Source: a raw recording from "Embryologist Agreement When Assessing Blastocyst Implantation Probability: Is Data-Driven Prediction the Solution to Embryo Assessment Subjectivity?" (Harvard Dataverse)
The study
143 time-lapse recordings, each of one human IVF embryo, were deposited with spreadsheets showing that embryologists and a model graded the videos for implantation probability. The work concerns agreement between assessors and data-driven prediction. There are no treatment or control groups.

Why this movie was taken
It is one of the 143 recordings, not chosen for what it shows, and may be uneventful. One living embryo lies in a round microwell of a time-lapse incubator (EmbryoScope-type, inferred). Grey is label-free transmitted light at one focal plane; there is no fluorescent marker. The large ring is the well wall. There are 469 frames, about 15.1 min apart (slightly uneven), from 0.7 to 118.3 h on the instrument's clock; zero is not stated (inferred: insemination). Frame 100 = 25.5 h, 200 = 50.5 h, 300 = 75.9 h, 400 = 101.0 h. Pixel size, insemination method, culture conditions, grade and outcome are not given. No stimulus or treatment is recorded. The compressed video was shrunk to 360 px, with corner labels blanked, fixed contrast and no registration; structures outside the focal plane may be missed. Abrupt whole-field shifts in position, focus or brightness are probably from the instrument or dish handling.

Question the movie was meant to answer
How does this embryo's appearance change over the recording, when do visible changes occur, and what could an assessor use to grade it?

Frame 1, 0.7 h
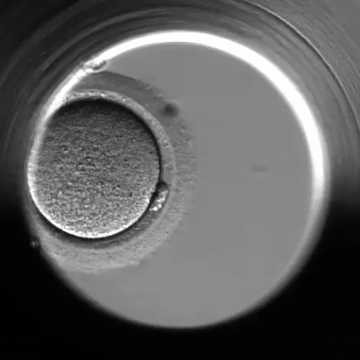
The subject is a single human egg, presumably just inseminated, at the start of the five days in which a zygote can become a blastocyst. The cell's large, yolk-poor cytoplasm carries the maternal mRNA, proteins and mitochondria that run the first divisions, until the embryonic genome takes over, mainly around the four- to eight-cell stage in other human embryos. Around it lie the perivitelline space and the zona pellucida, a glycoprotein coat that limits sperm entry and later holds the blastomeres together.

Sperm-triggered calcium oscillations normally restart meiosis, a second polar body is extruded, and two pronuclei form, meet and break down before cleavage, compaction and cavity formation. The recording lets an assessor judge the timing and regularity of these steps; it tests no treatment.

At 0.7 h the egg is one round, undivided cell with evenly granular cytoplasm and no discernible pronuclei, as expected this early. A small, uneven body in the perivitelline space is probably the first polar body, perhaps fragmenting, which would mean the egg had reached metaphase II. The granular outer halo is probably the zona. The lack of a cumulus mass fits a denuded egg, possibly after ICSI, but fertilization itself is not yet shown.

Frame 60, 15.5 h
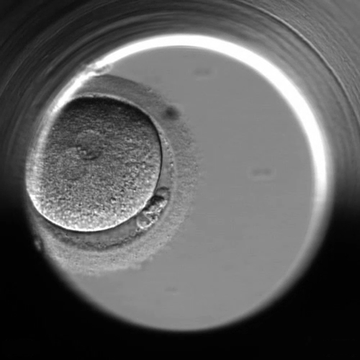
The egg has completed meiosis and become a zygote, with two pronuclei now assembled, in contact and enlarged. Between 4.2 and 4.5 h a small pointed body rises from the egg surface beside the fragmenting first polar body, and by 4.7 h it lies stretched along that surface. This is probably the second polar body, released close to the mean of about 3.6-4.0 h after time-lapse culture starts reported for injected human eggs [PMC11989818]. It supports activation by sperm. By 8.2 h several rounded bodies lie there.

One nuclear outline shows near the cell centre at 9.5-10.0 h, and by 10.5-11.0 h a second lies against it. By 15.5 h one pronucleus is larger and sharply rimmed beside a fainter partner, and dark spots, likely nucleolar precursor bodies, gather where the two meet. In other human zygotes, a sperm-derived microtubule aster brings the pronuclei together while DNA replicates, and nucleoli polarize toward the interface. Two pronuclei fit normal fertilization, although one focal plane could miss a third.

The cytoplasm is now finer around the pronuclei and coarser toward the polar bodies, suggesting organelle redistribution. The cell has also shifted within its zona, widening the gap near the polar bodies.

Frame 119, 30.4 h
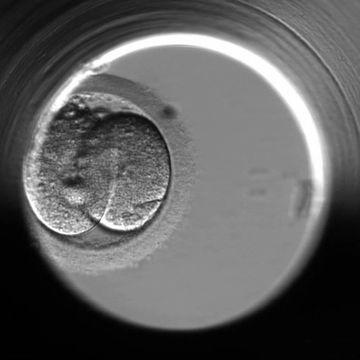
The zygote has finished its first cell cycle and become a two-cell embryo. The two adjoining pronuclei stay outlined until about 22.1 h, with nucleolar precursor bodies clustered at their interface, in line with normal fertilization. Both are gone by 22.6 h and the cytoplasm turns uniformly granular, as expected when CDK1-driven mitotic entry dissolves the envelopes and a spindle assembles.

At 24.8 h the cell is still undivided. By 25.1 h a second, rounder contour lies inside the cell outline, and at 25.3 h it is deeply ruffled. This is probably cytokinesis seen nearly along the spindle axis, with actomyosin contracting the cortex. A cleft separates two cells by about 26 h, and by 26.8 h two smooth blastomeres overlap, apparently similar in size. They remain undivided at 30.4 h, probably in the second interphase.

One blastomere presses the polar bodies flat against the zona as it spreads. Small rounded bodies at the other blastomere's edge are probably cytoplasmic fragments shed during division. Pronuclear breakdown, division timing, symmetry and this limited fragmentation could all inform grading.

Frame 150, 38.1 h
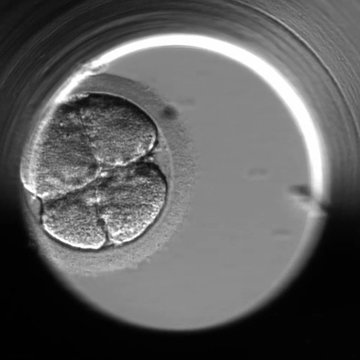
The embryo has gone from two cells to four, with both blastomeres dividing almost in step. They stay undivided through 37.6 h. From about 36.6 h their surfaces are smooth, their interface is sharp and both look elongated side by side, which probably marks mitosis, though no spindle or chromosomes can be seen. At 37.9 h the surface of one ruffles, and by 38.1 h a new boundary crosses both cells, notched at each end. It lies roughly across their long axes, as expected if each spindle aligned with the longer dimension and an actomyosin ring cut between its poles. The older interface now separates the left and right members of each pair.

The two-cell stage lasted about 12 h. Both divisions fall within about half an hour, so any three-cell stage was very brief. An assessor could note this synchrony and the broadly similar cell sizes.

From 32.9 h small rounded bodies emerge from beneath one blastomere where the polar bodies had been pinned, and by 37.4 h they sit in the cleft between the two cells. They are therefore probably the polar bodies, although fragments could be mixed in. At 38.1 h the closing cleft hides them.

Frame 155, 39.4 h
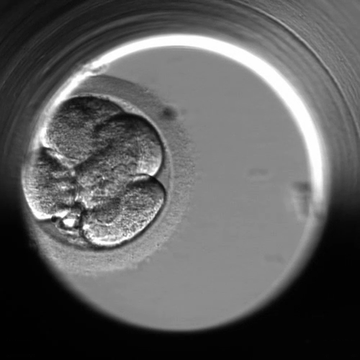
The embryo rounds off its four new cells and repacks them from a flat, paired layout into a more overlapping one. The freshly cut furrows open first: by 38.4-38.6 h they are wide, rounded notches at both flanks, so the daughters are probably still relaxing from cytokinesis. The cleft between the two lower cells deepens as well, and one upper cell ruffles and forms a step against its neighbour by 38.9 h. These last two boundaries lie along the old two-cell interface, so they part daughters of different mothers rather than sisters.

From 38.6 h one blastomere spreads across the embryo's centre, overlapping its neighbour in depth, and the cell across from it swings outward along the zona. Relaxing mitotic cortical tension and growing adhesion inside the confining zona probably drive this. The layout may be approaching a tetrahedron, common in four-cell human embryos, but one focal plane cannot confirm it.

Small bodies reappear in the lower cleft at 38.4 h, where the polar bodies had lodged before division, and a refractile cluster fills the widened gap by 39.4 h. Polar bodies are the likeliest content, with some fragments possible; an assessor might count them as mild fragmentation.

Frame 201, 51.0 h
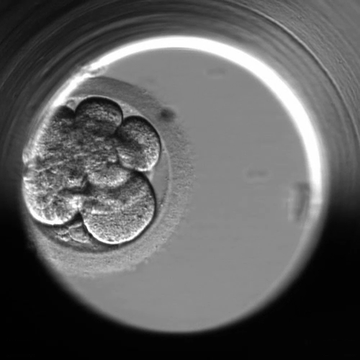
The embryo rests as four cells for most of this interval, then enters its third cleavage. From 41.4 to 47.2 h the blastomeres mainly settle against one another. Their edges cross where one lies over the next, which supports the non-planar, possibly tetrahedral packing. This long interphase probably covers DNA replication and growing embryonic transcription, known from other human embryos to rise around now.

Between 48.4 and 48.9 h one large cell draws in from the zona and new curved boundaries replace its outline, probably from mitotic rounding and cytokinesis, while its neighbour along the zona spreads inward. That neighbour then divides: it is one smooth, broad cell at 50.2 h and two rounded cells with a deep cleft at 50.5 h. At least five cells are therefore present by 51.0 h, probably six, but overlap prevents a firm count.

One large, smooth cell beside them looks undivided, so the divisions are staggered, unlike the near-synchronous second round. The four-cell stage lasted about 10 h. The small bodies persist in their cleft, which narrows and then reopens as the cells shift. Timing, synchrony and evenness here are gradable.

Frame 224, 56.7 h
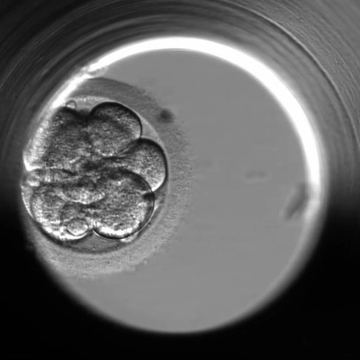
The embryo probably completes its third cleavage round by about 54 h, then settles into interphase at roughly eight cells. By 52.0 h the broad cell next to the fragment cleft has given way to smaller rounded profiles. The large smooth cell I thought undivided at 51.0 h is still recognisable then, but by 53.0 h smaller, irregular lobes occupy its place, so it probably divided in between. Rotation out of focus could look similar. As this happens, a neighbouring blastomere slides along the zona into the freed space.

From 54.0 to 56.7 h rearrangement slows, and two broad cells meet at a stable notch. Cell outlines stay scalloped and distinct, so compaction, which depends on E-cadherin adhesion and cortical actomyosin, has not visibly begun.

Small rounded bodies, probably fragments, now lie scattered between cells and against the zona rather than in one cleft. An assessor could note the roughly 5 h spread of divisions, the mild fragmentation and an uncertain cell count.

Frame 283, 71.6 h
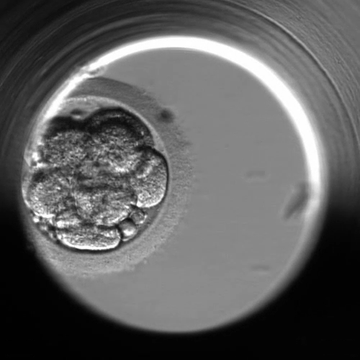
The embryo spends most of this interval at roughly eight cells, repacking rather than clearly dividing, and by the end it may be entering compaction. Between 59.2 and 64.0 h the central boundaries shift as blastomeres slide over one another, with a sudden rearrangement at 61.0 h. From about 62 h a small dome of granular cytoplasm emerges in the gap beneath the lower blastomeres, then spreads along the zona into a broad, flattened profile by 69.0-71.6 h. This hours-long spread is too slow for cytokinesis and probably reflects a blastomere moving into the focal plane; a large anucleate fragment is possible, since no nucleus is visible.

Individual cells remain traceable at 69.0 h, but by 71.6 h the central boundaries blur and the upper cells draw away from the zona. Strengthening E-cadherin contacts and cortical actomyosin tension could do this, though overlap could also blur boundaries, and the scalloped outline means compaction is at most beginning. Rounded fragments now cluster beside the flattened profile, so an assessor could note their persistence and whether that body joins the compacting mass.

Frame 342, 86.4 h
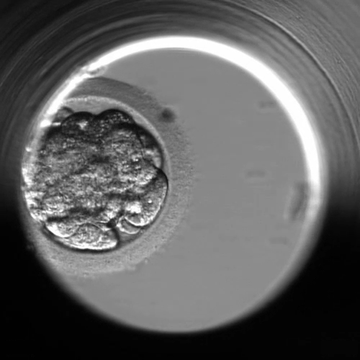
The embryo enters its fourth cleavage round, then compacts partially into an early morula. The blurring I took for compaction at 71.6 h reverses as cells round up. From 72.3 h the flattened lower body rises off the zona, and at 72.8-73.1 h it is a sharply outlined, almost spherical cell. By 73.3-73.6 h a second curved outline lies within it, and by 74.1 h it is flat again. This looks like mitotic rounding followed by probable division, so the body is very likely a blastomere rather than a fragment, although its furrow is not resolved. A central cell also rounds out by 73.8 h, and smaller profiles appear along one side, as expected when mitosis loosens contacts.

One upper blastomere still bulges separately at 76.6 h. By 79.1 h the central boundaries are gone and the cells form a continuous granular mass that persists to 86.4 h, a more convincing sign of cells flattening together through E-cadherin adhesion and cortical actomyosin tension. Compaction is incomplete, because peripheral cells stay lobed and more small domes line the upper margin from 81.4 h.

The lower body stays outside the mass, widens by about 79-81 h and contains several curved outlines by 86.4 h, so it probably now holds more than one cell. Fragments remain beside it. Excluded or extruded cells occurred in about half of human morulae in one time-lapse series [PMC9883889]. An assessor could grade compaction timing and the excluded cells.

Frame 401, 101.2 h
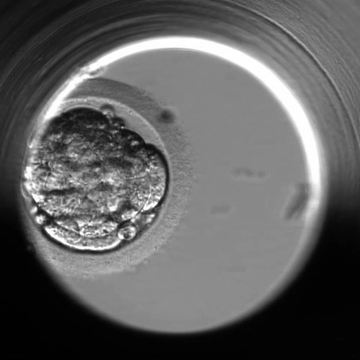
The embryo tightens from a partly compacted, lobed mass into a late morula that is smooth along one flank, where outer cells seem to be spreading over the rest, but still lobed beneath the upper zona. Until about 96 h a deep notch separates two bulging cells along that flank. By 97.9-98.7 h it has gone, and a thin, smooth crescent lies between a curved inner boundary and the zona. This fits outer cells flattening as they polarize, seal with tight junctions and begin trophectoderm differentiation, as known from other embryos, though no marker shows fate here.

A broad arc inside the opposite side at 91.4-93.7 h fades by 96.2 h. Its granular interior suggests overlapping cells rather than fluid, and no cavity is convincing at 101.2 h.

The lower body gains curved internal boundaries and becomes a crescent hugging the mass, as expected of cells rather than a fragment; whether it has joined is unclear. Small rounded bodies, probably fragments, sit outside the mass from about 87 h and along both margins at 101.2 h. An assessor could note late compaction, excluded material and no blastocoel yet.

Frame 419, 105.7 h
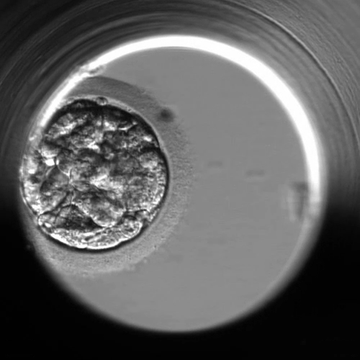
The embryo probably starts cavitating, becoming an early blastocyst that now fills its zona. In other mammalian embryos, trophectoderm Na+/K+-ATPase drives ions inward, water follows partly through aquaporins, and tight junctions retain the fluid. The outline changes little until 103.7 h, with lobes still leaving a gap beneath the upper zona. Inside, though, the first short, branching cell boundaries become visible at 102.7-103.2 h, and by 104.2 h they are sharp across much of the mass.

Between 104.2 and 105.7 h the notch between the upper and flank cells disappears, the embryo rounds out, and the gap nearly closes. Angular, clearer spaces now separate granular cells, especially near the lower crescent, suggesting several small fluid pockets rather than one blastocoel. Cell spreading could contribute to the rounding.

The crescent now follows the common outline, so its cells have probably joined the outer layer. Fragments are pressed against the zona, which has not clearly thinned. No inner cell mass is distinguishable yet; an assessor could time cavitation onset at about 103-106 h.

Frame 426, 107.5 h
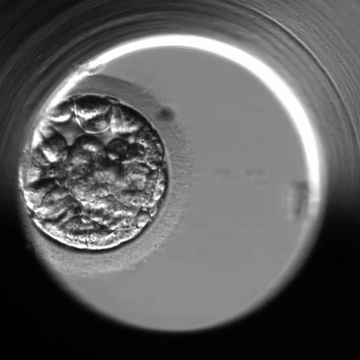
The embryo is now clearly cavitating: fluid is separating the upper outer cells from the cells beneath and opening a recognisable blastocoel. Small angular spaces appear beneath the upper cells at 106.2 h, widen by 106.7-107.0 h, and by 107.2-107.5 h form a smooth, clear cavity. Rounded cells border it below, and one outer cell bulges into it with a sharp convex edge, so this is more likely open fluid than overlapping cytoplasm.

In mouse embryos, pumped fluid under pressure splits cell contacts into many microlumens, which then merge into one. The pointed corners between cells here probably mark contacts being prised apart the same way, though merging itself is not resolved. The pockets I stressed near the lower crescent have not enlarged, so the dominant lumen lies on the opposite side.

The cavity is still small and the embryo has barely expanded. The granular cells below may include the future inner cell mass, but none is distinct. An assessor could time blastocoel onset at about 106-107 h.

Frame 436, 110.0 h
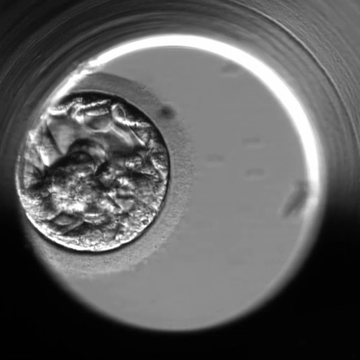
The embryo is inflating its blastocoel, and the rising fluid pressure is probably stretching the outer cells into an epithelium. The outer cell that bulged into the cavity at 107.5 h keeps its convex edge until 108.5 h, flattens at 108.8 h and has withdrawn by 109.0-109.3 h, leaving the upper cells as a thinner, angular band. A flank cell is drawn into a block with straight edges, and taut strands still link cells across the lumen, probably contacts not yet pulled apart. This supports trophectoderm differentiation, though no marker shows fate.

The embryo widens by only about 4% overall, and not steadily: it shrinks by 1-2% between 108.8 and 109.0 h, as if a little fluid leaked or the outer cells contracted, and regains that width within an hour. The cavity has therefore also gained room as cells flatten and repack. The beaded margin on the side opposite the flank cell smooths as the embryo presses against its zona, which thins little if at all.

Between 109.5 and 110.0 h the lumen deepens and the granular cells beneath gather into a more distinct mass topped by rounded domes. This is a candidate inner cell mass, but overlapping trophectoderm could look similar. An assessor could grade this as an early, still unexpanded blastocyst.

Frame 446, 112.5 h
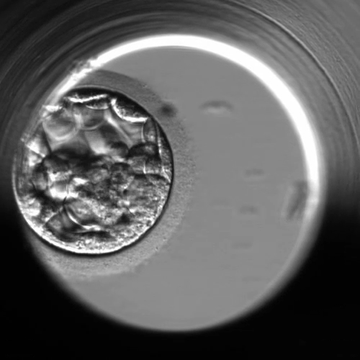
The embryo keeps pumping fluid into its blastocoel and now expands against its zona, widening by about 5% since 110.0 h despite drawing in by 1-2% at 111.8-112.0 h. The surrounding halo narrows slightly, perhaps the first zona thinning. Upper outer cells flatten into thin, scalloped arcs, and a flank cell is drawn into a straight-edged strip by 112.0-112.5 h, as expected for trophectoderm under tension. Strands still cross the lumen.

Beneath it, the cells rearrange within tens of minutes. Rounded cells separate along the flank from 110.5 h, and one protrudes into the fluid at 111.8-112.0 h. A broad granular mass gains a smooth outline by 112.0 h but loses it by 112.5 h. The domed cluster I proposed as inner cell mass at 110.0 h also dispersed, so that identification was premature; loosening contacts, mitotic rounding or focal shifts could each contribute.

At 112.0 h, during the small contraction, a smooth round profile appears beneath the upper cells and persists, probably a bulging trophectoderm cell or bleb. An assessor could note continuing expansion but an unsettled inner cell mass.

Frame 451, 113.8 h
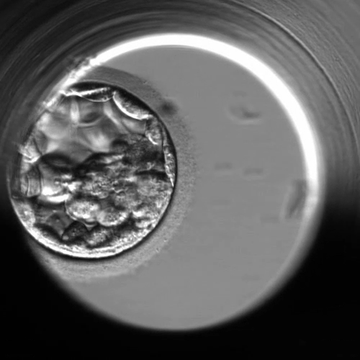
The embryo keeps inflating, widening by about another 5% in 1.3 h, and fluid now also seems to open beneath the granular cells as well as above them. From 113.0 h, dark angular spaces widen between the lower outer cells and the central cells. By 113.8 h a scalloped row of rounded, granular cells overhangs them. Pumped fluid is probably prising apart contacts there, so the pockets I had discounted at 107.5 h may be growing late. Whether they join the main blastocoel is unclear in one plane.

The outer cells keep stretching: the flank strip becomes a thin, granular profile against the zona, as expected for trophectoderm. The round profile beneath the upper cells fades, so it was probably a transient bleb or a cell leaving focus.

One central cell stands out at 113.3-113.5 h, then merges into the lobed mass. This mass is a renewed inner cell mass candidate, but it is loose and still rearranging, which would weigh on an assessor's grade.

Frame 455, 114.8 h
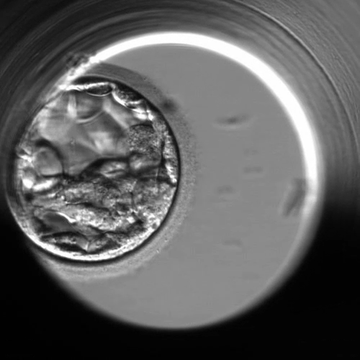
The embryo keeps inflating, widening by roughly another 4% in an hour, and the fluid pressure is probably pulling its cells into flatter shapes on both sides of the central mass. The rounded, granular cells that overhung the lower space at 113.8 h merge by 114.3 h into an elongated band. Beneath them, a pointed tether links two neighbouring outer cells to this band at 114.0-114.3 h, then shortens as those cells flatten against the zona. This looks like a contact being drawn out as fluid opens around it, though final separation is not shown.

Other cells round up instead. A granular flank cell becomes sharply outlined by 114.3 h, and between 114.5 and 114.8 h a cell across the lumen swells into a smooth dome. Mitotic rounding, blebbing or a shift in depth could explain either; no division is visible.

The central mass now spans the embryo as a loose, layered band, so an assessor could score good expansion but still no compact inner cell mass.

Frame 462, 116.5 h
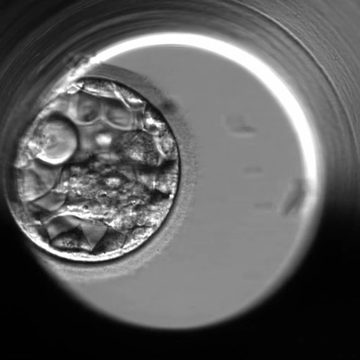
The embryo briefly contracts, then refills, ending these 1.7 h no wider than it began. Between 114.8 and 115.3 h its width falls by about 5%, roughly 15% of its volume if it shrinks evenly, and it regains that width by 116.5 h. The taut, straight flank strip slackens into a rounded cell at the same time, as expected if pressure dropped through a leaking junction or a contracting outer layer; which came first is not shown. Human blastocysts often collapse and re-expand, but clinical definitions require a larger loss, often half the trophectoderm leaving the zona [PMC10546075], and no gap opens here.

As the embryo shrinks, the dome across the lumen swells into a near-complete sphere by 115.3-115.8 h, then persists without a furrow. Its mostly clear interior, with granules toward the wall, makes mitotic rounding less likely than I allowed at 114.8 h; a large bleb or fluid-swollen, vacuolated cell fits better. The granular flank cell rounds at 115.0-115.3 h but loses that outline by 115.8 h, again without visible division.

Through 115.8 h the central cells form a broad granular mass reaching both flanks. From 116.0 to 116.5 h, as the embryo refills, clear pockets with taut, angular walls open beside it and beneath it, leaving the mass narrower and better bounded. Pumped fluid is probably peeling contacts apart. This strengthens the inner cell mass candidate, though it stays loose. An assessor could note the mild contraction and this unusual sphere.

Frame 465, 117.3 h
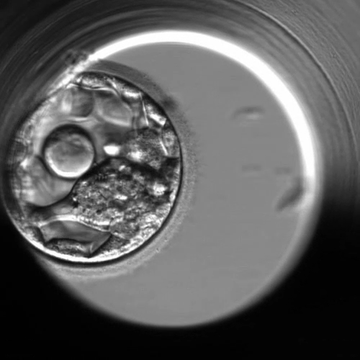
The embryo keeps expanding past its earlier width, gaining roughly 3% in 0.8 h, so its recovery from the brief contraction is complete, and fluid is probably reshaping its interior by opening larger compartments. At 116.5 h, angular partitions divide the spaces beside and below the central mass. By 116.8-117.0 h the side partition is replaced by a smooth, bulging boundary, and by 117.3 h the lower facets read as one broader space. Pressure probably pulled contacts apart and merged pockets, though partitions could also have left the focal plane.

The central cells draw together into a domed, granular mass with a sharp edge against the fluid, still broadly attached at the lower flank. This is the best inner cell mass candidate so far, although cell identity is unproven.

The sphere moves away from the wall, losing its visible granular base by 117.0 h, but enlarges by only about 4%, so most of its swelling was already over. A fluid-filled bleb or vacuolated cell remains likely; a tether out of plane is possible. An assessor could score continued expansion and a clearer inner mass.

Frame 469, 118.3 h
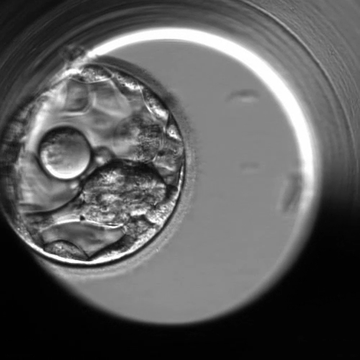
The embryo is still inflating as the recording ends, growing about another 4-5% in an hour, and its central cells are gathering into a compact inner mass. At 117.3 h this mass merged with granular cells along the lower flank. By 117.8 h notches and a small rounded cell mark that junction, and by 118.3 h the mass is a smooth-edged ovoid with narrower attachments, the cell below it drawn into an angular bridge. Strengthening adhesion among these cells, while fluid pressure peels away their outer neighbours, probably explains both changes. This strengthens the inner cell mass identification, though no marker confirms it.

The sphere holds its size, so its earlier swelling has paused. Small rounded vesicles appear between it and the mass from 118.0 h, probably blebs or fragments; they might tether it.

An assessor could score an expanding, unhatched blastocyst with late compaction of the inner mass, uneven trophectoderm and an unexplained sphere. Implantation potential cannot be inferred from this alone.

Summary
A human egg uses maternal stores to start dividing, then its embryonic cells adhere, polarize and pump fluid to build a blastocyst. This egg probably released its second polar body at 4.2-4.7 h. Two pronuclei lay together by 10.5-11.0 h and were gone by 22.6 h. The zygote became two cells by about 26 h and four at 38.1 h, nearly in step. A staggered third round, about 48-53 h, left roughly eight cells. Contacts blurred at 71.6 h, loosened as cells rounded up for a fourth round at about 72-74 h, then tightened into a partly compacted mass by 79.1 h, with some cells left outside.

Fluid pockets probably opened at 103-106 h, and a clear blastocoel followed by 107.2-107.5 h. The embryo then widened by about a third, interrupted by a brief 5% contraction at 114.8-115.3 h, stretching its outer cells into probable trophectoderm and narrowing the surrounding coat. By 118.3 h an ovoid granular mass, probably inner cell mass, had separated from much of the outer layer. Ion pumping, adhesion and cell fate are inferred from other embryos.

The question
The movie answers this partly. It clearly shows progression from an undivided egg (0.7 h) through uneven cleavage (51.0 h) and an incompletely compacted morula (101.2 h) to an expanding blastocyst (113.8 h) that remains unhatched at 118.3 h. An assessor could use two pronuclei (about 10.5-22 h), division timing and synchrony, mild fragmentation, late and incomplete compaction, cavitation at about 103-107 h, expansion and its brief reversal, outer-layer evenness and the late-forming inner mass. Exact cell counts, compaction onset and inner cell mass identity remain uncertain in one plane, and times assume zero is insemination. Without the grade or outcome, the movie cannot show which features mattered or predicted implantation.

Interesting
First, a smooth, mostly clear sphere swells inside the blastocoel from 114.8 h, just as the embryo briefly contracts, and lies beside the inner mass at 118.3 h. It could be a fluid-filled bleb, a vacuolated cell or an extruded one, and a pressure drop may have helped it form. I am confident that both the sphere and the contraction exist, but not what the sphere is or that they are linked. Focal stacks with membrane, DNA and viability dyes in donated research embryos could distinguish these.

Second, the lower body left outside the compacting mass at 79-86 h had rounded up like a dividing blastomere at 72.8-73.1 h, later gains internal boundaries, and follows the embryo's outline by 105.7 h. Excluded cells may have rejoined as trophectoderm; I am fairly sure they are cells, less sure they integrated. Nuclear lineage tracking with CDX2 and GATA3 staining could test this.

Third, fluid spaces open on opposite sides of the central mass, above by 107.5 h and below from 113.0 h. Separate lumens may merge, and their opening may help shape the inner mass. Two-sided opening is fairly secure, merging is not. Three-dimensional imaging with a fluid tracer and Na+/K+-ATPase inhibition could test both.

